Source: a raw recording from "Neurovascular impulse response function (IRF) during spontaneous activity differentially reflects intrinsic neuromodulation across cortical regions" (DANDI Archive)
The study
The authors use widefield imaging of the dorsal cortex of awake, head-fixed mice to ask whether the coupling between spontaneous neuronal activity and blood changes depends on neuromodulation. Some mice were recorded before and after noradrenergic receptor blockade.

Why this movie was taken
It is one of many recordings, a baseline before blocker injection, with no stimulus; the excerpt was not chosen for its content and may be uneventful. The female Thy1-jRGECO1a mouse has an implanted cannula and a window over one hemisphere, anterior up (the picture may be rotated or mirrored). Left: population neuronal calcium (jRGECO1a). Right: total haemoglobin, i.e. blood volume from reflectance; dilating vessels brighten. Both show the same field as change from each pixel's clip median, so steady differences are removed. The metadata lists GRAB_NE, but no norepinephrine panel is shown. The clip lasts 54 s of a 10 min recording, 0.3 s per frame; every second haemoglobin frame is interpolated. Images are smoothed; single cells are not resolved, and vessel artefacts can remain in calcium. Pupil, whisking and body movement were recorded. Scale not recorded.

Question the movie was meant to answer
How do spontaneous calcium and blood volume vary over time and across the cortex before blockade, and how are they related to each other and to behaviour?

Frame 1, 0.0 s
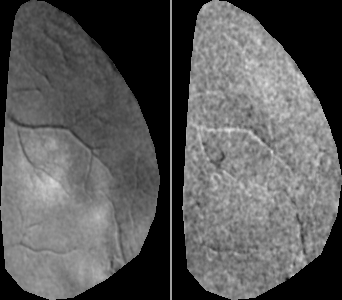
The dorsal cortex is in a regionally split state: pyramidal-neuron populations in the posterior and medial cortex are more active than their clip median, while frontal and lateral populations are quieter. jRGECO1a, which in Thy1 lines is carried mainly by excitatory neurons (PMC6181368), shows this as raised calcium behind a large surface vessel, strongest in two patches that probably lie in parietal or neighbouring sensory cortex.

These neurons sit in tissue fed by pial arteries and penetrating arterioles. In other work, local activity relaxes arteriolar smooth muscle through neuronal, interneuron and astrocyte signals, so blood volume rises about one to two seconds later. Noradrenaline from the locus coeruleus, which follows arousal, can constrict vessels directly and also alter neuronal firing. The recording asks how tightly calcium and blood volume track each other before its receptors are blocked.

Total haemoglobin does not match the calcium map now: parenchymal blood volume is close to median, slightly higher frontolaterally, as a lagging response might produce. The large vessel and its branch show paired bright and dark edges in both maps, which a slight brain shift produces, so this frame does not show whether the vessel is an artery or has changed calibre. One frame cannot establish timing. In these first seconds the pupil is at its recording median and body movement is above it, so the mouse is not fully still.

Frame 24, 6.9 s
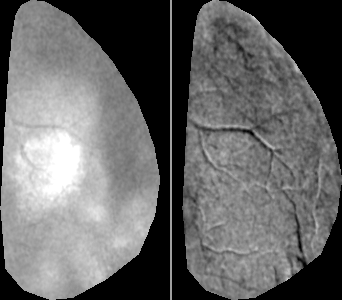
Neurons in one medial patch behind the large vessel fire a train of population bursts, at 1.8, 3.3 to 3.6, 5.4 and 6.6 to 6.9 s, reaching about 5 to 7% above median. The first also recruits lateral cortex. At 3.0 s lateral neurons burst while medial neurons are silent, and 0.3 s later the roles reverse. Posterior cortex, probably visual, is deeply quiet around 1.2 s, and central-lateral cortex at 4.2 to 4.8 s. The patch probably lies in limb or trunk somatosensory cortex, and the latest burst spreads in front of the vessel, probably into motor cortex. Body movement is about twice its recording median throughout, so sensory feedback from movement is a likely drive.

Blood volume stays 0.2 to 0.5 µM higher over the patch than elsewhere, most at 4.2 s, within a second of the second burst. That fits neurovascular coupling, although overlapping bursts blur each lag. It dips broadly at 5.4 and 6.6 s, deepest in central and then frontal cortex; reduced vasodilator drive or noradrenergic constriction could explain this. Paired vessel edges swap sides every 2 to 3 s in both maps, so a rhythmic brain shift, perhaps with breathing, explains most of the large vessel's change. At 5.4 s it is darker without a clear pair, so slight narrowing is possible.

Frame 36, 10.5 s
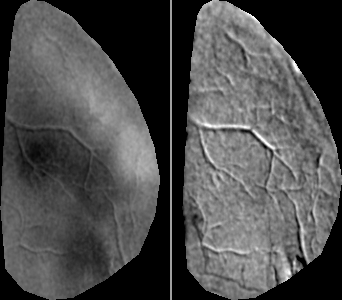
Activity in the cortex passes from the medial patch to a frontolateral band. After the 6.9 s burst, calcium in the patch falls over about a second, while central-lateral cortex becomes moderately quiet at 8.1 s; at 8.7 s small central-lateral and posterolateral groups stand out. The patch bursts again at 9.3 to 9.6 s, about 6% above median, then falls well below it by 10.5 s. Neurons in front of the large vessel are active at 9.0 and 9.9 s, followed by a band reaching lateral cortex, perhaps motor and whisker or face areas. Whisking is nearly twice its recording median around 8 to 10 s, so this sequence may follow a change in behaviour. A travelling wave is also possible; sampling is too coarse to decide.

Blood volume over the patch does not gain on other cortex after the 6.9 s burst: its excess shrinks from about 0.3 µM at 6.6 s to 0.15 µM by 7.8 s. Haemoglobin instead rises almost everywhere by 0.7 µM between 8.4 and 9.0 s, then drains to slightly below median by 10.5 s. A rise this fast and uniform does not look like local dilation. A global drive could contribute, and so could heart and breathing signals, which contaminate fast haemoglobin changes in other recordings (PMC10592480).

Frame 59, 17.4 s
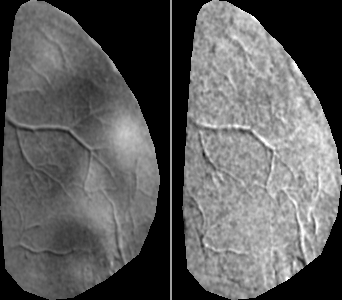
Bursts pass repeatedly from lateral to medial cortex, broken by a lull that silences much of the hemisphere. Lateral neurons fire at 10.8 s while posterior cortex is quiet, and the medial patch follows at 11.1 s. By 12.0 to 12.3 s about half the field is more than 3% below median, probably through lost shared drive or inhibition. Activity returns 0.3 s later in lateral cortex and in front of the large vessel, then medially at 12.9 s. Lateral neurons fire again at 15.3 s and most strongly at 16.5 s, nearly 8% above median, falling quiet in between. Whisking and body movement are then below their medians and the pupil is slightly smaller, so active whisking is an unlikely cause. Lateral somatosensory cortex is known to fluctuate strongly in resting mice (PMC10592480).

Blood volume shows no clear medial rise after 12.9 s. It falls by 15.0 s, most laterally, after the lateral silence at 14.1 to 14.4 s. It then climbs until 17.4 s, to about 1.0 µM laterally but 0.3 µM medially, 0.9 s after the strongest lateral burst. That fits local coupling with a lag near a second plus a wider rise. Rhythmic vessel edges fade and return in both maps, so they say little about arterial calibre.

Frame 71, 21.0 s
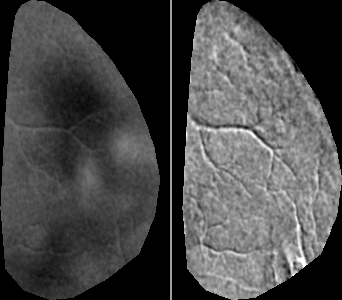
Neurons in lateral cortex switch off and on within less than a second, then activity passes to the medial patch. Lateral and central-lateral calcium falls well below median by 18.0 s, but a central-lateral group fires at 18.3 s, a weaker strip persists at 18.6 s, and a lateral group is active at 19.2 s. After some six seconds without a burst the medial patch fires from 19.5 to 20.1 s, with posterior cortex moderately active; by 20.4 s it fades while lateral cortex is quiet again. Body movement is increasing over these seconds, as expected if the medial patch receives limb or trunk feedback. At 21.0 s most populations are subdued, deepest in front of the vessel, leaving two small lateral and central groups near their median. Internally generated activity could also produce the alternation.

Blood volume loses its lateral excess by 18.6 s. Haemoglobin then jumps by about 0.5 µM almost everywhere between 19.2 and 19.8 s, only 0.3 s after the medial burst began and without favouring the patch, so local dilation is an unlikely cause. No medial excess follows by 21.0 s. Vessel edges nearly vanish from haemoglobin at 19.2 and 20.4 s yet persist in calcium; the rhythmic shift may be sampled slightly out of step in the two maps.

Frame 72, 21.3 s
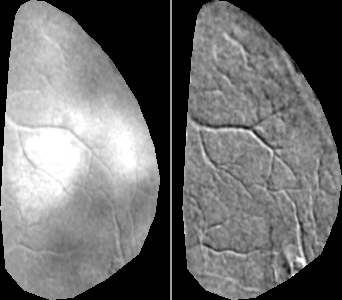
Neurons across much of the hemisphere switch from a widespread lull to joint activity within 0.3 s. The medial patch, below its median at 21.0 s, now bursts to about 7% above it. Lateral cortex, where a small group stood out, fires with it at nearly 6%, and a bridge of raised calcium joins the two in front of the large vessel. Frontal and posterior cortex rise less. As at 1.8 s, medial and lateral cortex can fire together, so alternation between them is not a fixed rule. So fast a shared onset suggests common drive, perhaps thalamic or long-range cortical input at the start of movement, or release from a synchronised quiet state. Body movement is about twice its recording median and rising over these seconds, so a movement onset is plausible, but 2 s averages cannot time it.

Parenchymal blood volume does not rise with the neurons, as expected if arterioles lag by about a second; this haemoglobin frame is interpolated, so it cannot show a fast change. Rhythmic brain shift could explain the vessel edges, but not these broad patches.

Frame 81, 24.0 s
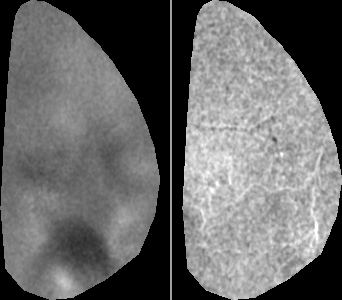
Medial cortex keeps firing on its own, showing that it does not need the lateral population with which it burst at 21.3 s. Lateral calcium drops to near its median by 21.6 s. The medial patch dips, then fires again at 21.9 s and, after a further dip at 22.2 s, strongly from 22.5 to 23.4 s while central-lateral neurons stay comparatively quiet. Such drops need no special mechanism: jRGECO1a half-decay in Thy1 lines is only 0.11 to 0.18 s (PMC6181368), so firing may simply stop. By 24.0 s the patch is back at its median and a posterior territory, possibly visual cortex, is quiet beside a small active group. Whisking and body movement rise and the pupil widens during this busiest medial epoch so far, which fits limb or trunk feedback together with arousal.

Blood volume rises broadly from 21.6 s, and from 22.8 s haemoglobin over the medial patch exceeds the average by 0.3 to 0.4 µM, about 1.5 s after the joint burst, as neurovascular coupling predicts. At 24.0 s thin medial and lateral vessels carry extra haemoglobin without paired edges, while calcium shows almost no vessel contrast. This favours dilating pial arteries over brain shift for these branches, though the large vessel does not join them.

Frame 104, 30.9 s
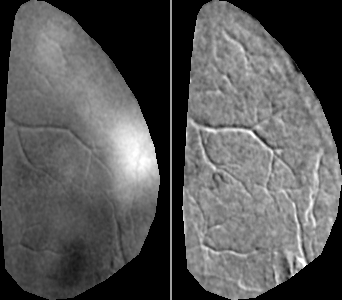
The medial patch keeps bursting, then activity passes to lateral cortex. Medial neurons fire at 24.9, 26.4 and 30.0 s; posterior cortex joins the first two bursts, and lateral neurons are deeply quiet just before the second. That burst wanes by 27.3 s. At 28.2 s neurons in front of the large vessel and a frontolateral band fire strongly while the posterior territory, possibly visual cortex, is deeply quiet. At 30.9 s lateral neurons fire strongly, with a weaker band reaching frontal cortex. This resembles the pattern at 10.5 s, so it is probably a recurring sensory-motor network, perhaps whisker or face areas linked with motor cortex. The posterior territory swings separately: active at 28.5 s, quiet again at 29.7 s. Body movement is high around 28 to 30 s, yet medial firing is mostly modest then, so movement does not fully set it.

Blood volume loses its 24.0 s peak by 24.6 s, rebounds at 25.8 s and falls broadly by 26.4 s, swings too fast and uniform to be local dilation. At 26.4 to 27.0 s haemoglobin is about 0.5 µM lower laterally than medially, shortly after the lateral silence and medial burst, supporting regional coupling. Any response to the 30.9 s lateral burst is still to come; rhythmic vessel edges limit any reading of arterial calibre.

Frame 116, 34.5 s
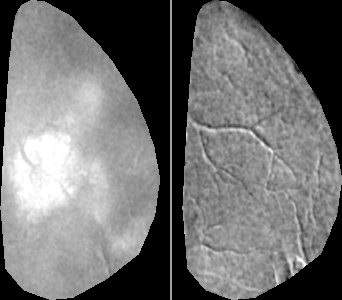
Lateral cortex fires and falls silent, and after a second lateral burst the medial patch answers within 0.3 s. The 30.9 s lateral response collapses by 31.2 s, and the frontolateral band falls well below median without extra haemoglobin there, so synaptic inhibition or loss of shared excitatory input is likelier than absorption by blood. Neurons in a narrow central-lateral strip are active around 32.4 s, then the medial patch modestly at 33.3 s, and frontal and posterior groups at 33.9 s. At 34.2 s lateral neurons burst to about 6% while the medial patch is deeply silent; at 34.5 s the medial patch fires at about 7%, with the strip and frontal and posterolateral groups, and lateral activity fades. The same lateral-to-medial order occurred at 3.0, 10.8 and 12.6 s, so it may reflect a cortical pathway or successive thalamic drive, with medial neurons rebounding from inhibition.

Blood volume shows no lateral rise 0.9 to 1.5 s after the 30.9 s burst; it is low, especially laterally, at 31.8 s, so a single brief burst may be too little to dilate arterioles visibly. The rise at 33.6 to 34.2 s is broad and soon stops favouring the medial patch, suggesting global drive. Any response to the new bursts is still to come.

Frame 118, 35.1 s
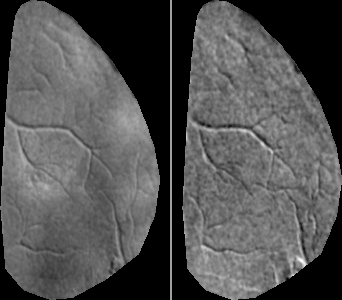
Neurons throughout the medial burst network stop firing together within 0.3 s. By 34.8 s jRGECO1a calcium has collapsed across the medial patch and its frontal and posterolateral partners, and the central-lateral strip has swung from active to below its median. Only the posterior part of the medial patch stays modestly active to 35.1 s, as after the 21.3 s burst, so local recurrent excitation may outlast the shared drive there. The strip stays slightly below its median, neurons become quieter posteriorly, possibly in visual cortex, and a small lateral group is mildly active. Because the indicator itself decays within 0.3 s, the drop shows that firing stopped together; loss of thalamic or cortical input or feedforward inhibition could each do this. Body movement is nearly three times its recording median around 34 to 36 s, so the burst may belong to a movement.

Blood volume does not rise over the patch just after this strong burst; haemoglobin is slightly lower there at 34.8 s, so its vascular response, if any, is still to come. Added absorption cannot explain the calcium fall. Paired vessel edges are strong in haemoglobin before calcium, part of the rhythmic shift that seems to be sampled out of step in the two maps.

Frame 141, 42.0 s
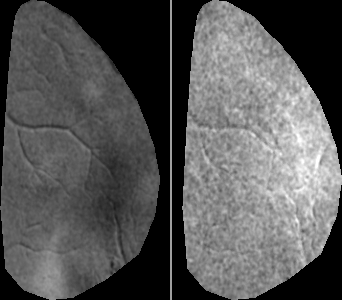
Neurons in lateral cortex fire repeated bursts that grow wider, and blood volume rises over the same region. The medial patch first fires at 36.0, 37.8 and 39.3 s, about 4 to 5% above median. Neurons in front of the large vessel flash at 35.7, 38.4, 39.0 and 40.2 s, and fall silent between, as at 37.5 s, when a posterolateral group fires with medial frontal cortex. Lateral neurons burst at 39.9 s, lapse at 40.2 s, and burst again at 40.8 s together with the central-lateral cortex, while cortex in front of the vessel is quiet. A weaker central-lateral band remains at 41.4 s. These are perhaps whisker or face sensory areas, with frontal cortex inhibited or losing drive.

By 42.0 s lateral calcium is below its median and haemoglobin is raised almost everywhere, most over lateral cortex, where it reaches 1.3 µM and thin vessels fill without clear paired edges. This comes 1.2 s after the widest lateral burst and fits arteriolar dilation plus a global drive. Added blood might deepen the calcium drop, though the two maps differ in shape.

The 34.5 s medial burst was followed only by a broad rise of about 0.5 µM at 36.6 s that did not favour the patch, so duration, region or arousal may shape coupling.

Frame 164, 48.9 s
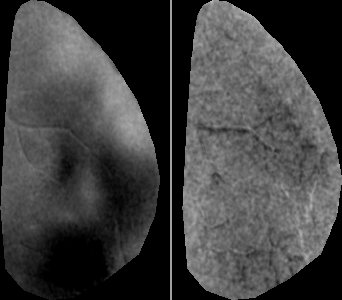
Neurons in the posterior territory, probably visual cortex, fall silent together twice, at 46.5 and 48.9 s, and recover in between by 47.4 s. Both lulls match the deepest earlier ones, at 1.2 and 12.0 s. The sharp border at 46.5 s suggests that a whole cortical area loses shared, perhaps thalamic, drive or is inhibited; absorption is not the cause, because haemoglobin does not rise there.

Elsewhere, activity moves from a focus in front of the large vessel (43.2 and 44.4 s) to a medial burst (44.7 to 45.0 s), a broad rise (45.6 s), the lateral patch (46.2 s), the medial patch (47.4 s), a wide lull (48.3 s) and a frontolateral band (48.9 s) opposite the posterior silence. Body movement is lowest around 42 to 44 s and then steady near twice its median, with a steady pupil, so the deepening swings do not mark a mouse settling down. In other mice anterior lateral frontal cortex also desynchronises from posterior cortex at rest (PMC10592480).

Blood volume loses its 42.0 s lateral peak by 43.2 s and rises broadly at 45.6 s. Lateral haemoglobin then exceeds the average by 0.5 µM at 47.4 s, 1.2 s after lateral activity, and posterior haemoglobin drops about 0.5 µM below it at 48.0 to 48.6 s, 1.5 to 2 s after the posterior silence. Both fit regional coupling. No clear medial rise follows the 47.4 s burst.

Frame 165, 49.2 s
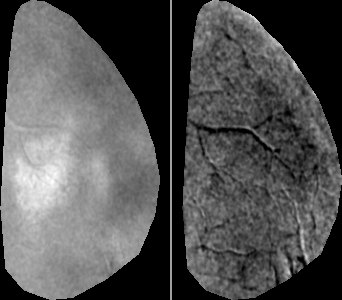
Neurons behind the large vessel leave the synchronised lull almost together: within 0.3 s the posterior territory, probably visual cortex, returns from deep silence to slightly above its median, while the medial patch fires a strong burst of more than 5%. The burst takes in a small medial group that was deeply quiet at 48.9 s, and a narrow central-lateral strip is also active. Lateral cortex recovers only to about its median, and the frontolateral band loses its activity as the others gain it. This resembles the 21.3 s onset, but without lateral recruitment. Common thalamic or cortical excitation probably ends the lull, with inhibition or lost input silencing the band. Pupil and movement averages show no step here, so a large change in arousal is unlikely, although 2 s averages could miss a brief one.

Parenchymal blood volume has fallen steeply almost everywhere, to about 0.75 µM below median from near median 0.6 s earlier. That is too uniform to explain the calcium pattern and too early to answer this burst. A global vascular or breathing-related signal could add to the delayed effect of the preceding lull. Vessel edges sharpen in haemoglobin as part of the rhythmic brain shift, so they do not show a movement.

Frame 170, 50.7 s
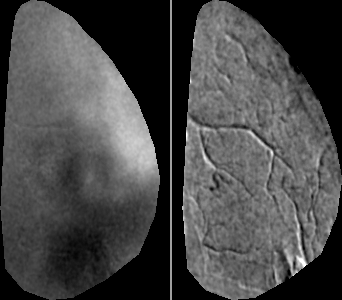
Neurons leave the medial burst in about 0.3 s and activity passes laterally, then frontally, before posterior cortex drops back into a deep lull. At 49.5 s only the front of the medial patch stays active as a lateral group fires. By 49.8 s the patch is below median and lateral activity has broadened, then a compact frontal focus stands out at 50.1 s. By 50.7 s a strong frontolateral band contrasts with silence in the posterior territory, probably visual cortex, which was modestly active 0.3 s earlier. This repeats the 48.9 s arrangement, so the medial burst interrupted the synchronised state only briefly.

Body movement and pupil stay steady across these seconds. The vessel edges that grow in calcium, and change polarity in haemoglobin, follow the same rhythmic brain shift as before, so they do not mark a movement.

Blood volume recovers partly and broadly, from 0.75 µM below median at 49.2 s to 0.3 µM below at 50.4 s, without favouring the medial patch. This suggests global recovery more than local coupling. Posterior haemoglobin remains the lowest, about 0.55 µM below median, as a delayed effect of the earlier posterior silence would predict. Less blood should brighten fluorescence, so absorption cannot explain the new silence.

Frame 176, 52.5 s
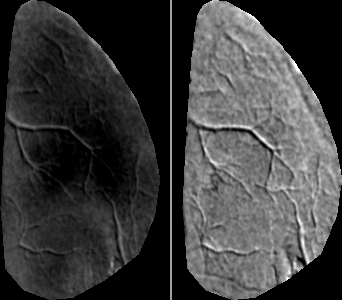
Cortical populations pass activity between regions within about 1.5 s, then fall quiet together. By 51.0 s the frontolateral band has weakened and posterior cortex has recovered, so the quiet posterior arrangement at 50.7 s was only momentary. Lateral neurons burst strongly at 51.3 s and medial neurons at 51.6 s, the lateral-to-medial order seen at 34.2 s, then posterior cortex, probably visual, joins at 51.9 s. The next focus, at 52.2 s, lies in front of the large vessel, so this is relayed or separately driven activity rather than one simple wave. By 52.5 s more than half the field is over 3% below median, deepest in central medial and lateral cortex, a lull as wide as the one at 12.3 s. Inhibition or loss of shared drive across areas probably causes it.

Blood volume dips at 51.6 s, then rises broadly by 52.2 s, most laterally, 0.9 s after the lateral burst. That regional excess fits local dilation, but the fast broad part is less certain because heartbeat and breathing can contaminate it. Vessel edges are strong in the same frame. The haemoglobin map at 52.5 s is interpolated, so it cannot time the lull; nothing in it suggests added blood that could explain the silence.

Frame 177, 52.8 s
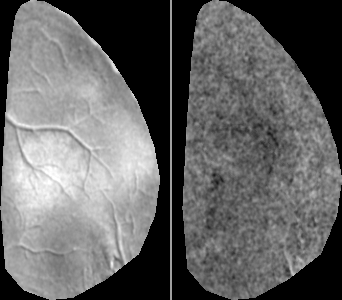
Neurons in medial and lateral cortex leave their shared lull together: within 0.3 s, the same populations that were most deeply quiet at 52.5 s become the most active, swinging by about 10% of baseline fluorescence. jRGECO1a calcium is highest in the medial patch behind the large vessel and extends across central cortex into the lateral population, while frontal and posterior cortex, including the probable visual territory, recover less. This repeats the joint onsets at 1.8 and 21.3 s. A trough and then a peak in one network suggests synchronised silence ending in a rebound, with common thalamic or cortical drive re-exciting both regions. Movement and pupil averages barely change around this time, so a large arousal shift is unlikely, though a brief twitch could be missed.

Haemoglobin has fallen almost everywhere from its 52.2 s level to below median, probably too fast for arterioles alone. Lateral cortex is spared, staying about 0.3 µM above the average, 1.5 s after the 51.3 s lateral burst, which fits local coupling. Paired vessel edges nearly vanish in haemoglobin while those in calcium persist, as at other points of the rhythmic shift. Less absorption might add to the general calcium rise, but not its regional pattern. Any dilation driven by this burst is still to come.

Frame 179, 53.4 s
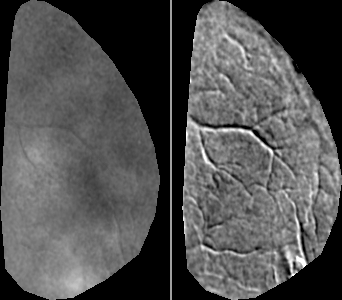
The joint medial-lateral burst breaks up region by region. By 53.1 s lateral populations have dropped to near their median, while medial neurons behind the large vessel remain active. By 53.4 s the medial burst has shrunk to a small group beside a vessel branch. The central-lateral strip is now the quietest, and a focus at the posterior margin, probably visual cortex, is active. Losing shared thalamic or cortical drive, or recruiting inhibition, could end the burst, with recurrent excitation perhaps sustaining the medial group.

Blood volume recovers slightly and broadly from its 52.8 s dip. Lateral haemoglobin stays above the average, and medial haemoglobin is still the lower of the two. At 0.6 s after the burst this is early for local dilation, so it does not yet test coupling.

Vessel edges grow in haemoglobin as they fade in calcium. Both follow one rhythmic brain shift, perhaps breathing, that seems to be sampled slightly out of step in the two maps, so their polarity at any single moment says nothing about vessel calibre.

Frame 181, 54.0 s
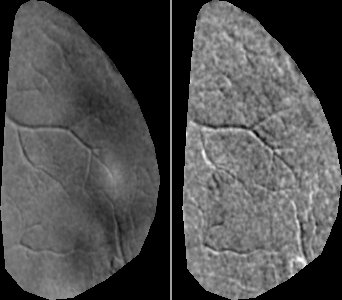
The cortex settles into weak, patchy activity after the 52.8 s joint burst. By 53.7 s the small medial group has switched off and a weak frontal focus, perhaps motor cortex, stands out, while a lateral territory beside a vessel branch falls 2 to 3% below median. By 54.0 s a group inside that territory has returned to about its median, and neurons in front of the large vessel, the central-lateral strip and a posterolateral patch are quiet. The group stands out mainly because its surroundings are silent, so this is a local recovery rather than a strong burst. Returning thalamic drive or release from inhibition could explain it; one spreading wave fits poorly.

Haemoglobin is close to median everywhere at 54.0 s. Medial cortex has regained about 0.3 µM since 53.4 s but does not exceed the average 1.2 s after the joint burst, so no clear local response to it is visible before the clip ends. Vessel edges strengthen in calcium and weaken in haemoglobin as the rhythmic brain shift continues.

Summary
Excitatory neurons of the dorsal cortex, reported by jRGECO1a, fire in regional bursts that start and stop within 0.3 to 1 s. Local activity and wider, perhaps arousal-linked, signals can relax arterioles, so blood volume should follow later and more smoothly. Noradrenaline can constrict vessels directly. The medial population behind the large vessel burst about twenty times, often 1.5 to 2 s apart (strongest at 3.3, 6.9, 21.3, 22.8, 26.4 and 34.5 s), mostly when the mouse whisked and moved more. Lateral cortex burst less often (notably 12.6, 16.5, 34.2, 40.8 and 51.3 s), several times 0.3 s before the medial patch; both fired together at 1.8, 21.3 and 52.8 s. Much of the hemisphere fell quiet at 12.0–12.3 and 52.5 s. Posterior cortex, probably visual, had its own deep lulls (1.2, 12.0, 46.5, 48.9 and 50.7 s). Total haemoglobin changed mainly across the whole hemisphere, with smaller regional differences. Paired vessel edges came from a rhythmic brain shift, perhaps breathing, that did not follow body movement, so they are poor evidence of arterial calibre.

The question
The movie answers partly. Fast, hemisphere-wide haemoglobin changes did not clearly follow average calcium, and some may be heartbeat or breathing sampled too slowly. Slow regional differences, after the shared signal is set aside, did follow: correlation was about 0.7 medially and 0.8 laterally, with haemoglobin 1.5 to 1.8 s later, and weaker (0.5) posteriorly. Examples are medial excess at 22.8–24.0 s, lateral excess at 17.4, 42.0 and 47.4 s, and a posterior deficit at 48.0–48.6 s after posterior silence. Single brief bursts, such as 30.9 s laterally or 34.5 s medially, had no clear local response. Coupling is therefore regional and delayed but not one-to-one. Medial calcium rose with whisking and body movement (correlation about 0.75 and 0.65 over 2 s averages), lateral calcium less so (0.4 and 0.5); blood volume tracked them weakly. Norepinephrine is not shown, and one baseline clip cannot show any effect of blockade.

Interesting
1. Posterior cortex fell silent as a sharply bordered block (46.5 s), recovered within 0.3 s (48.9 to 49.2 s), and lost blood volume relative to other cortex 1.5 to 2 s after the silence. This could be a local down state or loss of thalamic drive to one visual area. I am confident of the lulls, less so of the cause. Retinotopic mapping and thalamic recording or silencing would test it.

2. Lateral bursts preceded medial bursts by 0.3 s at 3.0, 10.8, 12.6, 34.2 and 51.3 s, yet both left lulls together at 21.3 and 52.8 s. A lateral-to-medial cortical pathway could explain the first, shared subcortical input the second. Confidence is moderate, because 0.3 s sampling could hide a faster rhythm. Analysing the full recording at its original frame rate, aligned to movement, would test it.

3. Lateral haemoglobin rose after lateral activity that was strong or repeated (16.5 s; 39.9 to 41.4 s) but not after the brief burst at 30.9 s. Arterioles might integrate activity over a second or more, or arousal might set the gain. Confidence is low. Optogenetic bursts of varied duration in each region, with norepinephrine monitored, would separate these.

